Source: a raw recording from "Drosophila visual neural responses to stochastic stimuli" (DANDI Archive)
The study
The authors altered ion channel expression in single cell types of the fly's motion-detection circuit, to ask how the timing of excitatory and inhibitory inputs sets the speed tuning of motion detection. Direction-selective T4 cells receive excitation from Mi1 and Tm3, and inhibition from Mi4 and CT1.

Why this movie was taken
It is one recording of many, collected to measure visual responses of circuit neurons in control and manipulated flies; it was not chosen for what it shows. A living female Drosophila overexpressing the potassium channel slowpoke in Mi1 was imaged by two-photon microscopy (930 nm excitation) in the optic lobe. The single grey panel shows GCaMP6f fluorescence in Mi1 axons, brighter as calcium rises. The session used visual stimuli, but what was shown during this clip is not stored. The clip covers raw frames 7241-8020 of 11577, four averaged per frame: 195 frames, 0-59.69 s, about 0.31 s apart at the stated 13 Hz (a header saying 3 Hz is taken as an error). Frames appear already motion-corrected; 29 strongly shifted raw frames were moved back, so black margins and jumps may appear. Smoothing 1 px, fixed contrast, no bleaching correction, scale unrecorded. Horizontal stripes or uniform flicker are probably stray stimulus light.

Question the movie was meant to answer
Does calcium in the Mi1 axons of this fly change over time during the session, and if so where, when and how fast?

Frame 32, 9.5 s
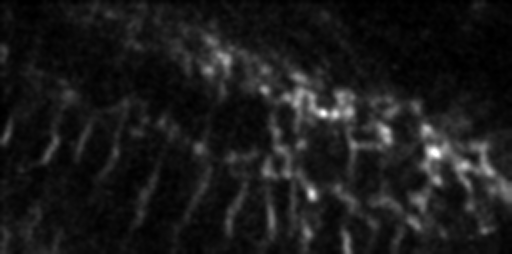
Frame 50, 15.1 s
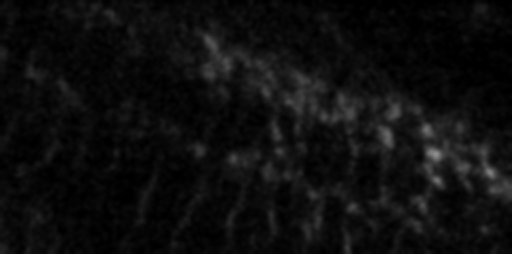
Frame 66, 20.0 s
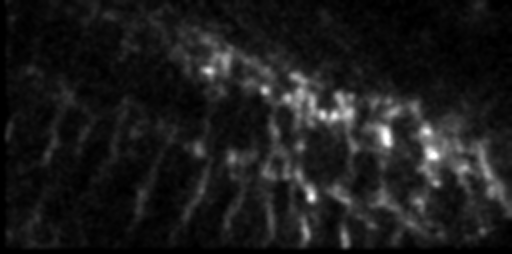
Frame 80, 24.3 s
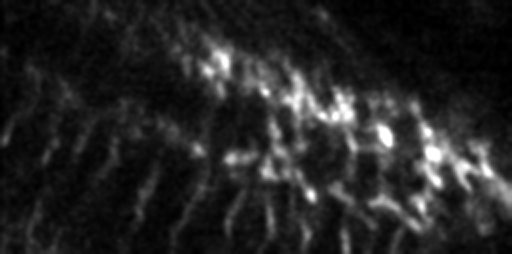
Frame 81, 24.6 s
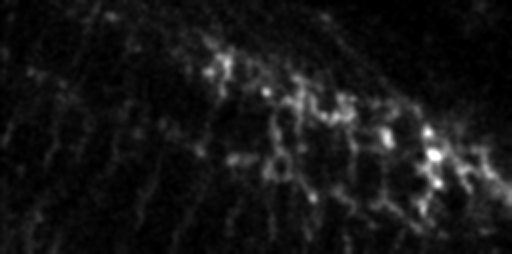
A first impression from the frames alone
Calcium rises are clock-regular while falls are jittered. The notes place rise onsets at frames 31, 64, 96, 129, 161 and 194. The intervals are 33, 32, 33, 32 and 33 frames, which is what a fixed 10.0 s period (32.5 frames) would give at this sampling. Half-falls near 4.8, 14.4, 24.7, 34.9, 44.2 and 54.5 s have spacings from about 9.3 to 10.3 s. A behavioural or intrinsic Mi1 rhythm would not be expected to keep such time, so onset is probably externally triggered, which is stronger than the 'roughly ten seconds' of the notes. The jittered fall could mean that each bright phase ends in a different stimulus state: if a stochastic stimulus is dark just before it stops, calcium falls early, as at 44 s. A summary comparison says a second fly of this genotype shares the cycle while a control clip shows it only weakly. That cannot be assigned to slowpoke, because the stimuli are unknown.

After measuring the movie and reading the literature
Mi1 calcium rises start on a ten-second clock
In this fly, calcium in the Mi1 axons starts to rise every ten seconds to within about a tenth of a second, and two other flies of the same genotype share the timing, so a programmed stimulus is very probably driving it; the claim that falls are less regular than rises does not hold once both are measured in the same way.

Mi1 neurons carry brightness increases to the T4 motion detectors. In this slowpoke fly the whole axon array brightens and dims about every ten seconds. The first reader said that rises keep clock time, falls are jittered, the clock is external, and the stimulus state at the end may cause the jitter. The tests that would settle the cause, a stimulus log and the full 13 Hz recording, could not be run. The matched test of rises against falls came out against the claimed contrast.

What holds is the start of the rise. All 6 of 6 rises begin at the stated frames. Their feet have a period of 10.005 s and scatter by 0.07 s about an exact grid, close to what a perfect clock gives at this sampling; other definitions give 0.11-0.15 s.

An external trigger is the best explanation. Counted from recording start, rises begin at 6.04 s of the cycle here and 5.85 s in a second slowpoke fly. A third slowpoke fly is bright in the same half (p<0.001). Separate animals' internal rhythms should not share a phase with the recording. But the phase is not shared by the three non-slowpoke movies (0 of 3), so a programme common to all sessions is not shown, and genotype and stimulus stay confounded.

The contrast with the falls fails. The reader compared rise feet with half-falls. Scaled to each cycle and without the sixth fall, which coincides with a displacement of about 24-28 pixels, scatter is 0.11 s for rises and 0.14 s for falls at 20% height, 0.13 and 0.23 s at 30%, but 0.42 and 0.23 s at 50% and 0.56 and 0.24 s at 70%. Thus the climb is more variable than the fall; only the first moment of the rise is exact. The second fly shows no contrast (variance ratio 0.86). Half-falls in the first fly still exceed a simulated clocked fall (0.23 against at most about 0.17 s), so a stochastic stimulus remains possible, unproven.

Averaging four frames limits the timing but cannot make a ten-second cycle; the period is 130 raw frames, so 'ten seconds' assumes 13 Hz. The excerpt offers only six cycles.

One NaChBac fly of two rises mainly near 0.5 s of the cycle, where slowpoke flies begin to fall (5 of 6 rises). This is a lead only.

The source paper could not be opened; its Methods probably state the schedule. The nearest paper opened, PMC13211874, shows Mi1 axons rising and staying up in full-field light. What remains new is only the timing of this clip: ordinary stimulus-driven biology.

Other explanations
1. Fixed-length stimulus; fall timing varies with response level, plus displacement in cycle 6: about 60% as the account of the falls. For: scaling cuts SD from 0.35 to 0.23-0.27 s; pre-fall peak against fall phase r=0.67 (n=6, not significant); 15983342 falls are regular. Against: 0.23 s remains above the simulated floor.
2. Stochastic stimulus ends in different states (the reader's idea): about 30%, can combine with 1. For: dandiset title says stochastic stimuli; bright phases fluctuate 1.5-2.0 times more in 3 of 3 slowpoke movies; plateau climb also varies by cycle (rise 70% SD 0.56 s), as a varying stimulus would give. Against: falls regular in 15983342. Untestable here.
3. Variable stimulus duration: about 5%. 
4. Intrinsic or behavioural rhythm: about 4%. Against: fixed period and shared session phase in 3 of 3 slowpoke flies. For: not shared by the 3 other movies.
5. Slowpoke-caused rhythm: about 2%; genotype and stimulus are confounded, since the shared phase is seen only in slowpoke flies, but a genotype cannot set a phase relative to recording start without an external trigger.
6. Focus drift, bleaching, display: about 1% for the cycle. Large displacement only at frames 176-182; saturated pixels 0.03%.

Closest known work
PMC13211874 (opened at passages): nearest paper opened. Mi1 axon terminals with GCaMP6f give a transient calcium rise and then a sustained plateau to full-field light, with a response at light offset. Same: stimulus-locked, sustained Mi1 axon calcium. Differs: known flashes, C2 silencing, no slowpoke, no cycle-to-cycle timing. Left as new: only the timing numbers of this clip and the shared session phase of 3 slowpoke flies.
PMC6079023 (search opening only; not opened): Mi1 calcium falls when L1 is stimulated; different question.
PMC8371135 and PMC3628981, search openings only: OFF-pathway responses; slowpoke in larval locomotor rhythm. Neither opening reports this.
PMC9474608 (source; could not be opened).

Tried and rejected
Stripe noise and dark pixels as a stimulus trace: dark pixels follow the signal in the two strong movies, so not independent. Fitting the start of each fall: unstable, SD 0.55 s, because the plateau fluctuates. Session-phase test in non-slowpoke movies: ran and failed, 0 of 3. First clock simulation stopped on an error and was redone. Matched-landmark test: ran and went against the rise/fall contrast. NaChBac and control clips lack clean rises and falls for edge timing. Full-recording period fit and stimulus alignment: cannot be run. Literature searches found nothing closer.

